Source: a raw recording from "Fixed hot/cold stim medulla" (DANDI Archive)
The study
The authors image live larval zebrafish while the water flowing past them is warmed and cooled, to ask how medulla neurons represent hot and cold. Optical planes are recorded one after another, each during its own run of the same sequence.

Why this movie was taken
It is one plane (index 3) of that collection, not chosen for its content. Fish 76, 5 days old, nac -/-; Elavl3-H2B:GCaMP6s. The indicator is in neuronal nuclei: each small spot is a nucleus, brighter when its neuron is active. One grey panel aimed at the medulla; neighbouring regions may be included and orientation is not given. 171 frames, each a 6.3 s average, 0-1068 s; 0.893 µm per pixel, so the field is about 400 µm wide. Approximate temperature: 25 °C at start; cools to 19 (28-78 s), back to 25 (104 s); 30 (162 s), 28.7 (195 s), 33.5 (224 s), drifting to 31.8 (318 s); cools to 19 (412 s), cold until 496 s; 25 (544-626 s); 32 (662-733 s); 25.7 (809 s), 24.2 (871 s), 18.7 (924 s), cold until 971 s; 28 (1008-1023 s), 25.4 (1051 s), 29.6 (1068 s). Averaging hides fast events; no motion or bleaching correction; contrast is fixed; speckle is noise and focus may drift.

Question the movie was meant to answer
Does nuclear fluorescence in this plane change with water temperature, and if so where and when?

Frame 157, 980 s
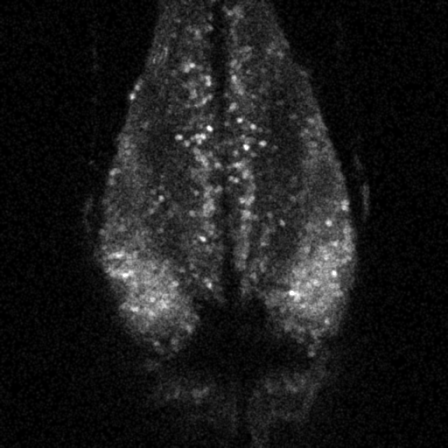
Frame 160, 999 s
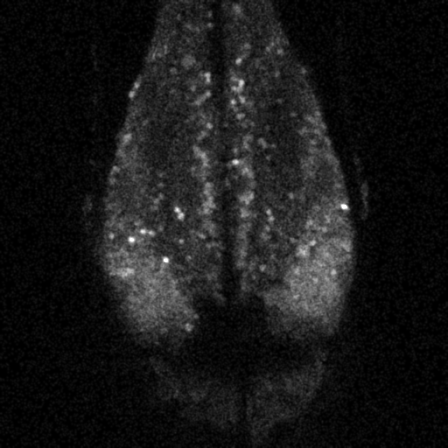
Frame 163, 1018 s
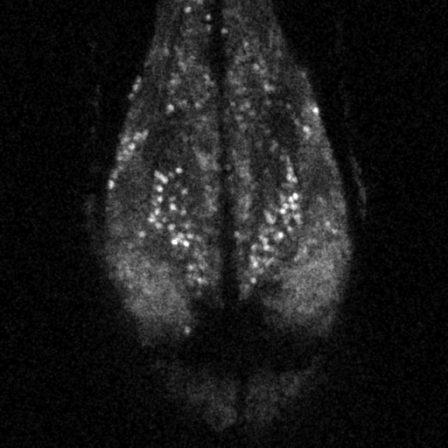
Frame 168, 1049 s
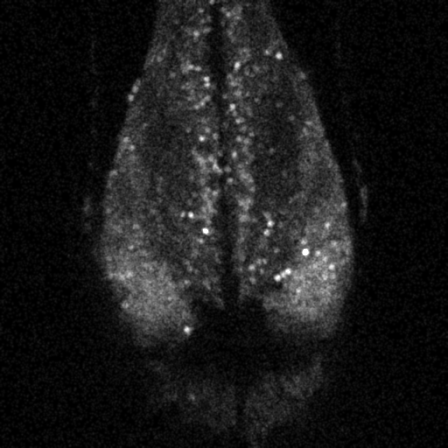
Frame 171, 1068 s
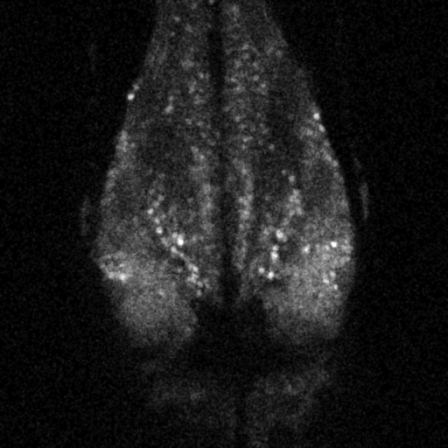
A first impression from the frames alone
The chains fire as a brief event at about 28 °C, then shut off with little temperature change. Seen: the chains are dark at 1005 s, bright on both sides at 1018 s and mostly gone by 1030 s, although the water stays near 28 °C to 1023 s. On the earlier plateaus, including the 28.7 °C dip at 182-195 s, they stayed lit for minutes. Temperature tuning with slow nuclear calcium decay does not easily give so short an event. Inference: near threshold the network may be triggered as a discrete, perhaps movement-linked burst that becomes sustained only with stronger heat, or it may adapt quickly when drive is weak. The plane is displaced here, but it remains so after the chains fade.

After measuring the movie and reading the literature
Warm-active hindbrain cells fade as water cools
In one fish, two chains of warm-active hindbrain cells lit for only about 13 seconds late in the recording, and they went dark as the water cooled below about 28 °C, although why they lit late is not explained.

In this fish two beaded chains of hindbrain nuclei light up whenever the water is hot. The first reader saw them flash on and off near the end although the water seemed steady near 28 °C, and suggested a movement-linked burst or rapid adaptation. Tail motion was not available, so the movement idea cannot be tested directly.

The flash is real. Frames 161-162 are dark, 163 and 164 bright on both sides, 165 nearly dark. Forty nuclei chosen without looking at this part of the movie averaged 0.74 and 0.55 of their hot plateau, then 0.10; the first two values are 8 and 6 SD above cool frames. Focus does not explain the fade: anatomy outside the chains correlates 0.93 between frames 164 and 165. Averaging over 6.3 s cannot create the flash but hides its finer timing. Bright lateral edges are not a consistent part of it.

The switch-off is ordinary. The record says cooling began at 1023 s, within frame 163, and by frame 165 the water was about 27.3 °C. A curve relating brightness to temperature, fitted before frame 150, explains 96% of variance with a midpoint of 28.4 °C. The chains fell to half at 28.7 and 28.5 °C on earlier cooling ramps and at 27.9 °C here. The earlier dip that left them lit reached only 28.7 °C. A published indicator decay of 3.5-4.1 s allows such a fall.

The switch-on is not explained. The chains were dark at 28.2-28.3 °C in frames 161-162, yet bright at 28.0 °C in frame 164, and the last ramp lit them only near 29.5 °C. A fixed threshold cannot give that order, and held-out correlation is only 0.63. Lag, temperature-log error or a history effect are possible; fitted lag, rate and cold-history terms did not settle it.

Plane 2 of the same fish, in its own run, flashes in the same frames, though on the right only and at 3 to 4 SD. That argues against a spontaneous burst, not against a swim reliably triggered by the stimulus. So 1 of 5 other movies repeats it. Planes 5 and 6 did not, but were poor tests; fish 90 rose slowly and weakly. The claim therefore covers one fish.

No source paper was found. The nearest paper opened, PMC10310322, already reports temperature-driven hindbrain neurons, some mixing temperature with swimming. What remains here is a threshold estimate and a late onset in one animal.

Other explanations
Movement-linked burst: about 0.1. For: abrupt onset with little temperature change; behaviour cells are enriched in hindbrain. Against: same frames in an independent run of another plane; position/depth change begins several frames earlier and outlasts the event. Decisive test (tail record) not possible; a swim reliably triggered by the stimulus remains open. 
Fast adaptation at weak drive: about 0.05. Against: the fade coincides with cooling; an adaptation term worsened held-out error in both planes (0.047 against 0.044, 0.035 against 0.029). 
History-dependent onset after deep cold: about 0.15, on top of warm tuning. For: late onset on both final ramps in both planes. Against: a cold-history term fitted before frame 150 took the opposite sign and worsened held-out error (0.049 against 0.044, 0.034 against 0.029). 
Simple lag: refitted on all frames, about 2 s raises r only to 0.69 and 0.68, so it does not fully explain the onset either. 
Rate coding: near zero in training, worse held-out. 
Focus or drift: about 0.02 for the fade. 
Averaging: cannot create the event, but could hide a shorter burst inside frames 163-164.

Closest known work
Nearest opened: PMC10310322 (passages): larval zebrafish, nuclear indicator, random heat stimuli with tail recording; reports temperature-driven hindbrain neurons, rate-of-heating cells almost exclusively in the hindbrain, cold-excited cells, and cells mixing temperature and swimming. Differs: no slow hot/cold flow and, in the passages read, no paired chains with a steep range near 28 °C. Left as new here: only the threshold estimate and the late onset, in one fish. 
PMC12151342 (passages): temperature-plus-behaviour cells in a behavioural and modelling study; no new imaging. 
PMC5985529 (heat-evoked swimming circuit; cited within): could not be opened, a lead only. 
PMC8197303 (passages): heat-stress calcium, cites zebrafish Trpv1 as sensing heat at or above 25 °C; not this cell group. 
PMC8154985 (passages): indicator decay 3.5-4.1 s; used for timing only.

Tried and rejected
Whole-region contrast was contaminated by cool-active nuclei, so warm nuclei were selected. The first registration script failed on a library argument and was replaced. Matching nuclei between 163 and earlier hot frames gave 0.18-0.32 overlap in plane 3 (0.15-0.39 in plane 2), somewhat above shift controls: same chains, not one-to-one cells. Cell fraction above half plateau is noisy and in plane 2 inside its cool-frame range. Plane 2 event frames are 3.8 and 2.8 SD, weaker than plane 3. Slow-decay, lag, rate, adaptation and cold-history models gave no meaningful held-out gain. Temperature was interpolated from the record's rounded breakpoints and held constant after 1068 s.

